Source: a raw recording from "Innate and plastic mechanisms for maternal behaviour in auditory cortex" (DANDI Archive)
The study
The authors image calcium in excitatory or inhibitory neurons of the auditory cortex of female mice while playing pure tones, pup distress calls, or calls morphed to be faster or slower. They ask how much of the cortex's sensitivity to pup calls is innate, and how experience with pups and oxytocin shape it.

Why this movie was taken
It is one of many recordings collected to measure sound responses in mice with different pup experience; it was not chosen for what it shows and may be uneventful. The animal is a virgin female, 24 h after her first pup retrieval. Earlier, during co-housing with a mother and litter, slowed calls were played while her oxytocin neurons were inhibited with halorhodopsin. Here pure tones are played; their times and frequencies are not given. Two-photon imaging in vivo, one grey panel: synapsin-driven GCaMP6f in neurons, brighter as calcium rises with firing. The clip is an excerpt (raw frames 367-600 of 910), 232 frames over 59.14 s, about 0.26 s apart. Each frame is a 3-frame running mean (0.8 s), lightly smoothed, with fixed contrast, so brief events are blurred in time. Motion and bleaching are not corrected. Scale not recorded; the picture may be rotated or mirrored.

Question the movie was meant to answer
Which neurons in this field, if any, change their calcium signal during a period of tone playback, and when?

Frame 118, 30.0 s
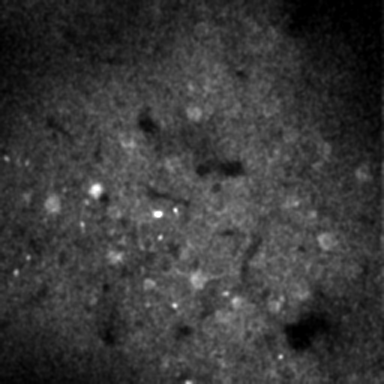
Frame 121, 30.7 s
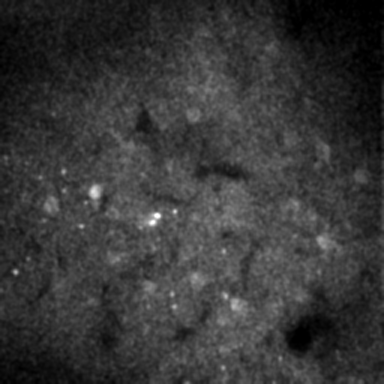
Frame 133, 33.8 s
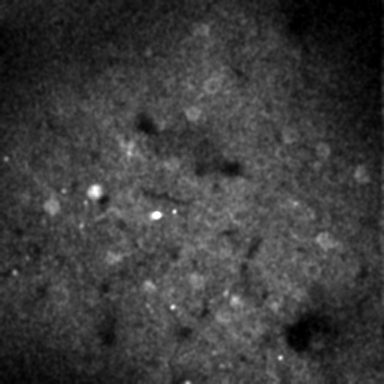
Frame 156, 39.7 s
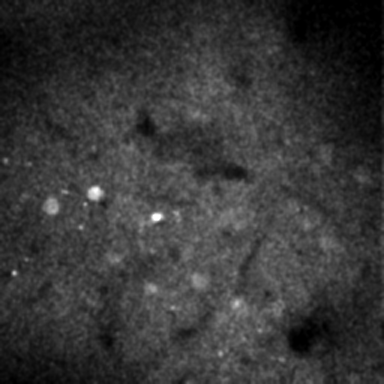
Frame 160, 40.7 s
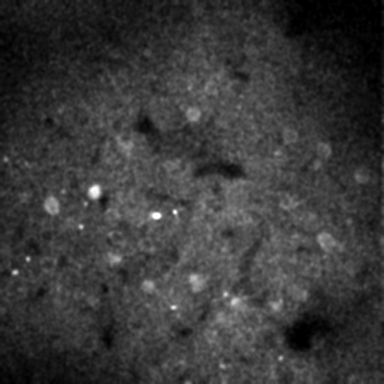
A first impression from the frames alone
A nearly invisible neuron becomes repeatedly active and keeps a visible soma between bursts. Seen: for the first ~28 s this site shows at most a faint smudge, even when the capillary and central spots are sharp. From 30 s it bursts near 30, 38.4, 43.8, 52, 56.8 and 58.9 s. Between many of these bursts (33.8, 35.3, 40.5, 48.1, 50.4 s) a pale soma remains visible. Inference: the neuron may have moved from near silence to sustained low-rate firing with bursts, through changed drive, excitability or brain state. This step in the between-burst level is separate from the growing peaks already noted. Slow depth drift centring the cell is a strong rival, though drift alone cannot explain bursts seen between stable landmarks.

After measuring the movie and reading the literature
A quiet brain cell starts firing repeatedly
One neuron in a mouse's hearing cortex was almost dark for half a minute, then lit up in repeated bursts and stayed partly lit in most gaps between them; image movement is an unlikely cause, but whether sounds or the cell's own state drove the change could not be tested.

The cause of this event could not be tested: sound times, behaviour, depth stack, cell type and three quarters of the recording are missing. What follows concerns one cell and one transition, chosen because it looked striking.

A multipolar neuron in the lower middle of this auditory cortex field is almost lost in its surroundings for 29 s, with a soma-to-ring brightness near 1.20. It then shows 8 separate peaks of 1.9 to 2.7 between 30 and 57 s and is still rising at the end. Dendrites light up with bursts. The reader's burst times hold. A soma was faintly visible at 11 s, in a badly registered stretch, so the earlier silence may not have been complete.

The glow between bursts is real. In 5 of 5 gaps named by the reader the soma reads 1.5 to 1.9, against about 1.2 in early frames with similar landmarks. None of 16 other sites, 13 of them somata, shows a sustained rise, and in an unselected scan this was 1 of 60 sites whose late and early ranges separated. Drift is therefore unlikely, though the depth proxy is only moderately skilled. Running averages of 0.8 s cannot fill 3-s gaps, and every-third-frame sampling keeps the level.

A changed resting level is not supported. Near 33 and 55 s the cell falls to about 1.35, and decay from the preceding bursts can account for that. Yet decay alone falls short at 35-36.5 and 49-51.4 s for all 5 decays measured in this field. Frequent small events between the bursts are the simplest reading; that they are spikes is inference.

Three causes remain open: preferred tones falling in the second half, a change in brain state, or a change in this cell's own drive or excitability. Three other cells also had their largest events after 43 s, which favours a shared influence; unchanged image motion and the lack of a positively correlated partner do not.

No soma in 5 other movies was confirmed doing the same. Two sites of 300, apparently axonal puncta, turned on late, and 4 turned off. Because the clip is an excerpt, a cell active on and off could look like a first onset. The nearest work opened describes induced persistent firing of interneurons; the source paper could not be opened. This is an ordinary event, confirmed in the pixels, of modest interest.

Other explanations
Alternatives to increased activity:
1. Axial drift: about 5%. Against: proxy-matched frames, 0 of 16 other sites with a sustained rise, dendrite-filling bursts. For: brief excursions modulate the trace (early r 0.6 with component 1), component 1 is somewhat higher late, and no z-stack exists. The depth proxy has only moderate skill: late r for the other sites runs from -0.07 to 0.65, and 0.10 for the target.
2. Decay alone filling the gaps (bursts real, no small events): about 25%. Fails at 35-36.5 and 49-51.4 s for 5 of 5 measured decays, but succeeds at the two troughs. Decay in a strongly active cell may differ.
3. Light damage or overload: about 5%. Against: near-return to early level at 55 s.
Possible causes of increased activity, none testable here:
4. Tone responses, about 40% (conditional). No sound times. Late intervals are irregular, 1.3-8.2 s.
5. Arousal or population state, about 30%. For: among the few cells with clear events, A, E and G have their largest ones after 43 s. Against: image motion unchanged (0.47 early, 0.46 late) and no significant positive correlation with any of 16 sites.
6. Cell-specific drive or excitability, including persistent firing, about 30%.

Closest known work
PMC3952511 (passages opened), the nearest opened: persistent barrage firing in cortical interneurons, including neurogliaform cells in vivo. Same: a cell enters lasting firing. Differs: anaesthetised somatosensory cortex, induced by injected current, recorded by patch. Left as new: only an uninduced instance in auditory cortex, in one cell of unknown type, with bursts; whether it is the same phenomenon is untested.
PMC7616379 (passages opened): most layer 2/3 neurons are silent in a task and can be recruited by light. Differs: recruitment was experimental, barrel cortex.
PMC8376248 (abstract only): fewer than half of visual cortex neurons stay active across any two sessions. Differs: between sessions.
PMC4492006 (abstract only): irregular superficial pyramidal firing, rates rising on waking. Differs: population statistics.
PMC10216262 (abstract only): arousal and locomotion modulate somatostatin cells in auditory cortex. Differs: behaviour was measured.

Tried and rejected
First registration failed on a library argument, redone in a check. Landmark components are only a proxy for depth: their maps could not be read as images, and their skill is moderate. Frame-correlation matching is weak. Deconvolution gives rates that depend on the assumed decay, so it was replaced by the decay-only test. Correlating the target with 16 sites gave no significant positive value; the significant ones were negative (B late; G over the whole clip; M both), from an unreliable circular-shift test on short traces, and are unexplained.
Projection, averaging, excerpting: each frame is a 3-frame mean of a single plane. Averaging smears bursts by about half a second each way but cannot fill a 3-s gap; taking every third frame gives 1.55-1.77 at 48-51 s for all 3 offsets. Fixed contrast is the same for all frames. The excerpt (234 of 910 raw frames) cannot create the bursts, but it can make one silent spell in a cell that is active on and off look like a first onset. That is untested.
Correction to my first draft: it counted twelve other somata; there are 13.

